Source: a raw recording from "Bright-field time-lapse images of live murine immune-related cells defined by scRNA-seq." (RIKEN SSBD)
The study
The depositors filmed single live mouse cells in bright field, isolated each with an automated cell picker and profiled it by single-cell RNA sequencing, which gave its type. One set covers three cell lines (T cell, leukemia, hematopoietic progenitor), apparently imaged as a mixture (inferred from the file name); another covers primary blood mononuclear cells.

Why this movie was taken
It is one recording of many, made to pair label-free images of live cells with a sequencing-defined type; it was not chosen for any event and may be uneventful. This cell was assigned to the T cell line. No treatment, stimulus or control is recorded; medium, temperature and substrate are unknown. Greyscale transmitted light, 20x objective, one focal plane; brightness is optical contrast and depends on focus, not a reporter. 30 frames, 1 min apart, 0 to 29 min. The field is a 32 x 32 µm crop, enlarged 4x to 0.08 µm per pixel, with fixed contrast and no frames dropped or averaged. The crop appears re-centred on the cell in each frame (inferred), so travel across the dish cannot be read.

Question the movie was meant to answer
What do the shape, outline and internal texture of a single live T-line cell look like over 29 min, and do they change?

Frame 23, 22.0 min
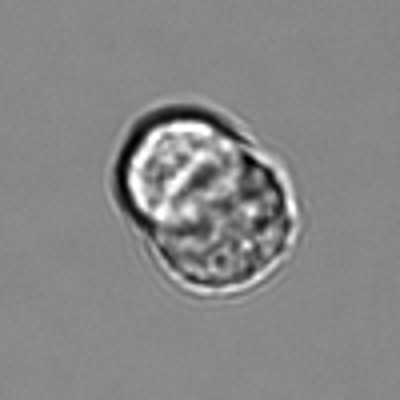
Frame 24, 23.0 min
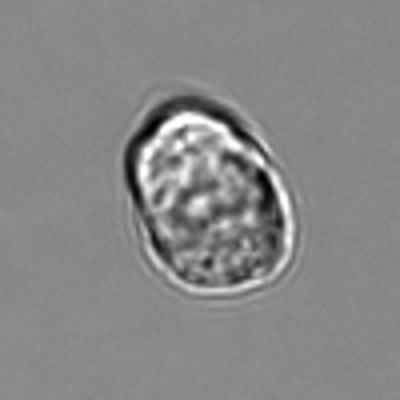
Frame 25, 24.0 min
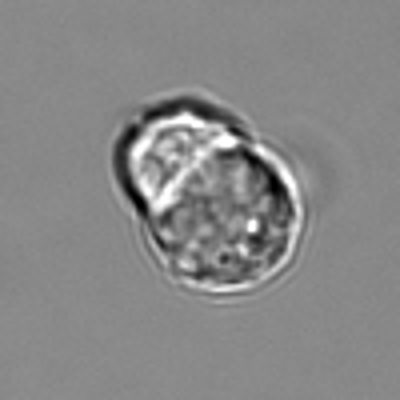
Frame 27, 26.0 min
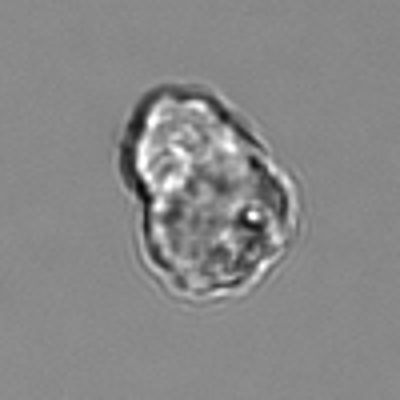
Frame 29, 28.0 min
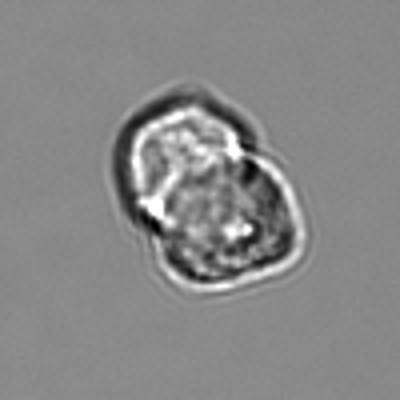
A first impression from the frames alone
An intermittent line crosses the waist and makes the cell look bipartite. Seen: a short band beside a dark one at 22 min, a straight flank-to-flank line at 24 min, patches at 25 min, almost nothing at 26 min, a kinked line at 27 min, and broken streaks with very bright wedges at the notches at 28-29 min. The line meets the lobe's bright inner rim, so the lobe looks almost enclosed. Inference: it could be a deep membrane fold, the lower edge of a lobe lying partly over the body, a cortical remnant, the nuclear edge, or a contact between two cells. Its loss and return within 1-2 min are hard to fit to a fixed wall unless focus changed. The background does not explain it, and it bears on whether one cell was sequenced.

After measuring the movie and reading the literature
A here-and-gone line across a pinched T cell
A bright line crosses the waist of one pinched T-line cell clearly in 3 of 30 one-minute frames and less clearly in a few more, fading in between; its cause is not known, though a fold or step where a bulge meets the cell body fits better than a lasting wall between two cells.

A T-line cell is pinched into a lobe and a granular body, and a bright line comes and goes across its waist. That much is seen. In 3 of 18 traced frames (22, 24 and 27 min) the line is stronger and more continuous than every path traced in the same way inside the body; the frame at 28 min is borderline. Between them, at 23 min, it is at control level; at 26 min it is faint though not fully lost. A search not told where to look chose the waist strongly at 22 and 24 min, but chose the lobe rim at 27 min, and bright texture in other cells can score as high.

Why it appears is untested. There is no z-stack, membrane or DNA label, and no RNA count. The most likely reading is a furrow or step in thickness where the body's rounded shoulder meets a lobe at another height. The line bows toward the lobe by 4-8 pixels in the four line-like frames, more than in the others, and the lobe rim has reversed contrast while the body rim has not. Reversed contrast usually means a different height relative to focus (established knowledge, not tested here).

Some results went against this reading. If the line were the body's edge it should be darker on the body side; that test failed (p 0.17 against non-line frames, 0.16 against controls), and the 24-min frame has the wrong sign. A narrower neck did not clearly go with a stronger line (p 0.07). Nor can a plain change of tilt be excluded, though lobe-rim inversion and body sharpness do not predict the line (rho -0.08 and 0.01).

A lasting wall between two cells is unlikely, since the cell is one smooth outline at 6-9 min and its area is ordinary. The evidence cannot rule it out, so it remains open whether one cell was sequenced.

In 1 of 5 other movies, a leukemia-line cell shows a similar line in one frame at a deep waist (contrast 91, against 36 and 33 in the frames on either side). Two cells do not make a rule for either line.

The record says nothing of this and no paper was found. The nearest paper opened, PMC4522647, describes a bleb joined to a round body by a contractile neck in confined melanoma cells. What is left as new is small: an intermittent bright-field line at such a waist, with no known cause. Its main use is as a caution when label-free images are used to call one cell or two.

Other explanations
Change of local focus or tilt making a permanent edge visible: about 15%. Rim index and body sharpness do not predict it, but both are crude and cannot measure tilt.
Cortical ring or old cortex at a bleb neck: about 15%. Right place and pace; no actin label, and cortex may give little bright-field contrast.
Nuclear edge near the neck: about 12%. A rounded grey area lies under the arch in 28; but the line reaches both flanks.
Two cells in contact, or late division: about 8%. The lobe looks almost enclosed in 25 and 28. Against: one rounded outline without a line in 7-10; area 179 um2, within T-line medians 176-214 um2, though area cannot exclude two small cells. Needs RNA counts or a z-stack.

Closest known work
Nearest opened: PMC4522647 (passages). Confined, non-adherent melanoma cells make one large bleb joined to a spherical body by a thin neck, with dense cortex around the body and myosin II at the neck. Same: lobe, body, neck. Differs: stained confocal, other cell type, confinement; no come-and-go bright-field line in the passages read.
PMC7028084 (passages): Arp3-depleted mouse T cells bleb, also in bright field; expansion about 19 s, retraction about 32 s, none in controls. Differs: faster blebs, a knockdown.
PMC9337749: the word search returned only references.
PMC8253594, PMC4328143, PMC11068741 and PMC9763939: abstracts or openings only.
Left as new: only the label-free, minute-scale appearance and loss of a waist line, in two cells, without a known cause.

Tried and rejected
A check (chord search) was captured by the rim and discarded. Edge polarity was put forward first, then tested and not supported. Neck width did not reach significance. Global focus and lobe-rim inversion did not predict the line. Could the record's form create it? Yes in part: transmitted light in one focal plane superposes edges at different heights, so a line may be an overlap and its loss a tilt; one-minute sampling may miss faster changes. Frame averaging is ruled out (none done), repeated frames were not found, enlargement is unlikely because the line is about 3 original pixels wide, and re-centring cannot draw a line inside one frame.
Limits: notches set by eye after seeing the line; paths seek bright ridges, as do the controls.

